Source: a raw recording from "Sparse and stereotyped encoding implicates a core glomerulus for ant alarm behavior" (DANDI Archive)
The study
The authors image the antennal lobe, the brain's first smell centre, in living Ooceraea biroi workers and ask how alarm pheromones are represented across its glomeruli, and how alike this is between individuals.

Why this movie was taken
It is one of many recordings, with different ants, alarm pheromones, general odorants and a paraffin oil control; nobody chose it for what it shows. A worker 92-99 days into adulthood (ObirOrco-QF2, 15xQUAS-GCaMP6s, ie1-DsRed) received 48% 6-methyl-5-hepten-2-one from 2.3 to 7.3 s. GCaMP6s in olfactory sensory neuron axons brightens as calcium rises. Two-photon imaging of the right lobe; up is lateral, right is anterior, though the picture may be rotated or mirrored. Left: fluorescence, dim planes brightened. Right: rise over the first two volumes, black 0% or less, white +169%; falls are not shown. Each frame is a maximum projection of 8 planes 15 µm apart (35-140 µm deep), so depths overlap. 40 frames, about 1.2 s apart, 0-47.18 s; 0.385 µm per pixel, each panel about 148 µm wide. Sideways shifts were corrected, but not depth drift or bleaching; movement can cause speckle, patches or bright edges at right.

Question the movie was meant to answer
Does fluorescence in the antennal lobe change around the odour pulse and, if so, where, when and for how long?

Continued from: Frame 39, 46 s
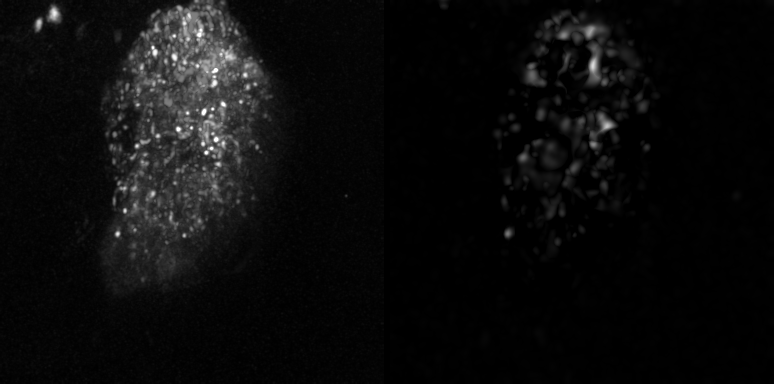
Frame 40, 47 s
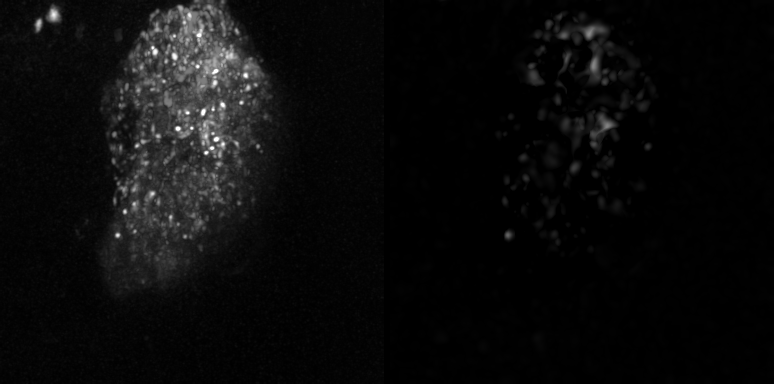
The ketone-driven terminals end the recording almost 40 s after the pulse with a weak residual signal, still not shown to be at rest. The lateral compartment dims within one volume but keeps its shape, while speckle thins through the lobe, the central disc nearly fades and the anterolateral band weakens. Such shared dimming points to another small change in sampled depth rather than a sudden burst of calcium clearance. In the fluorescence image the terminals have been back near their pre-odour brightness since about 35 s, which suggests that most of their calcium has cleared, although bleaching and depth drift could lower it too.

The central core dims again along with its neighbours while keeping its form, repeating its dependence on tissue position, and the case for slow late activity there weakens further.

Overall, the movie best supports sparse sensory input: a small posterior-edge cluster, probably one to three glomeruli, rose within about 1.3 s of onset, stayed high well past offset and then declined gradually. Weak responses elsewhere cannot be excluded beneath the movement.

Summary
Olfactory sensory neurons carry odour information from the antenna to the antennal lobe, where axons sharing a receptor generally converge on one glomerulus. GCaMP6s reports calcium in those terminals, so this movie shows sensory input, not the lobe's output. The terminals were quiet at 0 s. By about 4 s, roughly 1.3 s after ketone onset, one small cluster near the posterior edge of the lateral lobe brightened. By 5 s it comprised two touching compartments, the lateral one near the top of the rise scale. Ketone binding, faster spiking and calcium entry would explain this. Calcium stayed high through the pulse and beyond it; a one-volume dip at 10 s was mostly a depth shift. From about 11 s the lateral compartment declined gradually. Volumes with similar lobe-wide speckle give a fall by half about every 8 s, down to a weak remnant by 36 to 40 s. Tissue movement drove the swings superimposed on this decline, so an exact return to rest was never established.

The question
The movie answers it for one place. Fluorescence clearly rises during the pulse in one posterior-edge cluster of the lateral lobe, probably one to three glomeruli. The rise appears by 4 s, is strongest from 5 to 8 s and still holds about half of that at 17 s, roughly 10 s after offset; 0, 8 and 19 s show the contrast. Its compact shape, its brightening in the fluorescence image and its persistence while speckle faded support real calcium input. A second recording of the same ketone in this ant shows a rise at the matching place that also outlasts the pulse and largely fades by about 20 s. The end here is unclear: moderate at 24 s, almost gone at 36 s and weakly back at 47 s. Later central, anterolateral and medial rises mostly follow movement, so weak additional responses are neither shown nor excluded. The cluster is probably not specific to this ketone: in a recording of 4-methyl-3-hexanol from this ant, the matching place responded along with two other clusters, whose matching places stay near zero here. No paraffin oil control was examined.

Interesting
The cluster's input outlasted the odour by about 10 s and then faded slowly. Ketone lingering in the antenna, prolonged receptor firing or slow calcium clearance could cause this, and might prolong an alarm signal. I am fairly confident of the persistence, which recurred in the second recording and in one of two other ants given this ketone, but not of its cause. Antennal recordings with measured odour delivery, shorter pulses and lower concentrations would separate these.

The touching compartments rose unequally, the lateral one first and most strongly. They could be neighbouring glomeruli whose receptors differ in ketone sensitivity, or one unevenly driven glomerulus. I am moderately confident of the unequal rise, but unsure of the boundaries. Finer depth sampling with a concentration series, followed by glomerular staining, would test this.

Lobe-wide speckle appeared from the third volume, around odour onset, and recurred until the end. This does not show that the odour moved the brain. The first two volumes define zero, so speckle must be faint in them, and the lobe changes about as much between those two as it does at onset. Muscle contraction or haemolymph pumping may move it throughout. Movement is likely, but a link to the odour is only a guess. Filming the ant during ketone and paraffin oil trials, while tracking depth with a calcium-insensitive label, would test it.

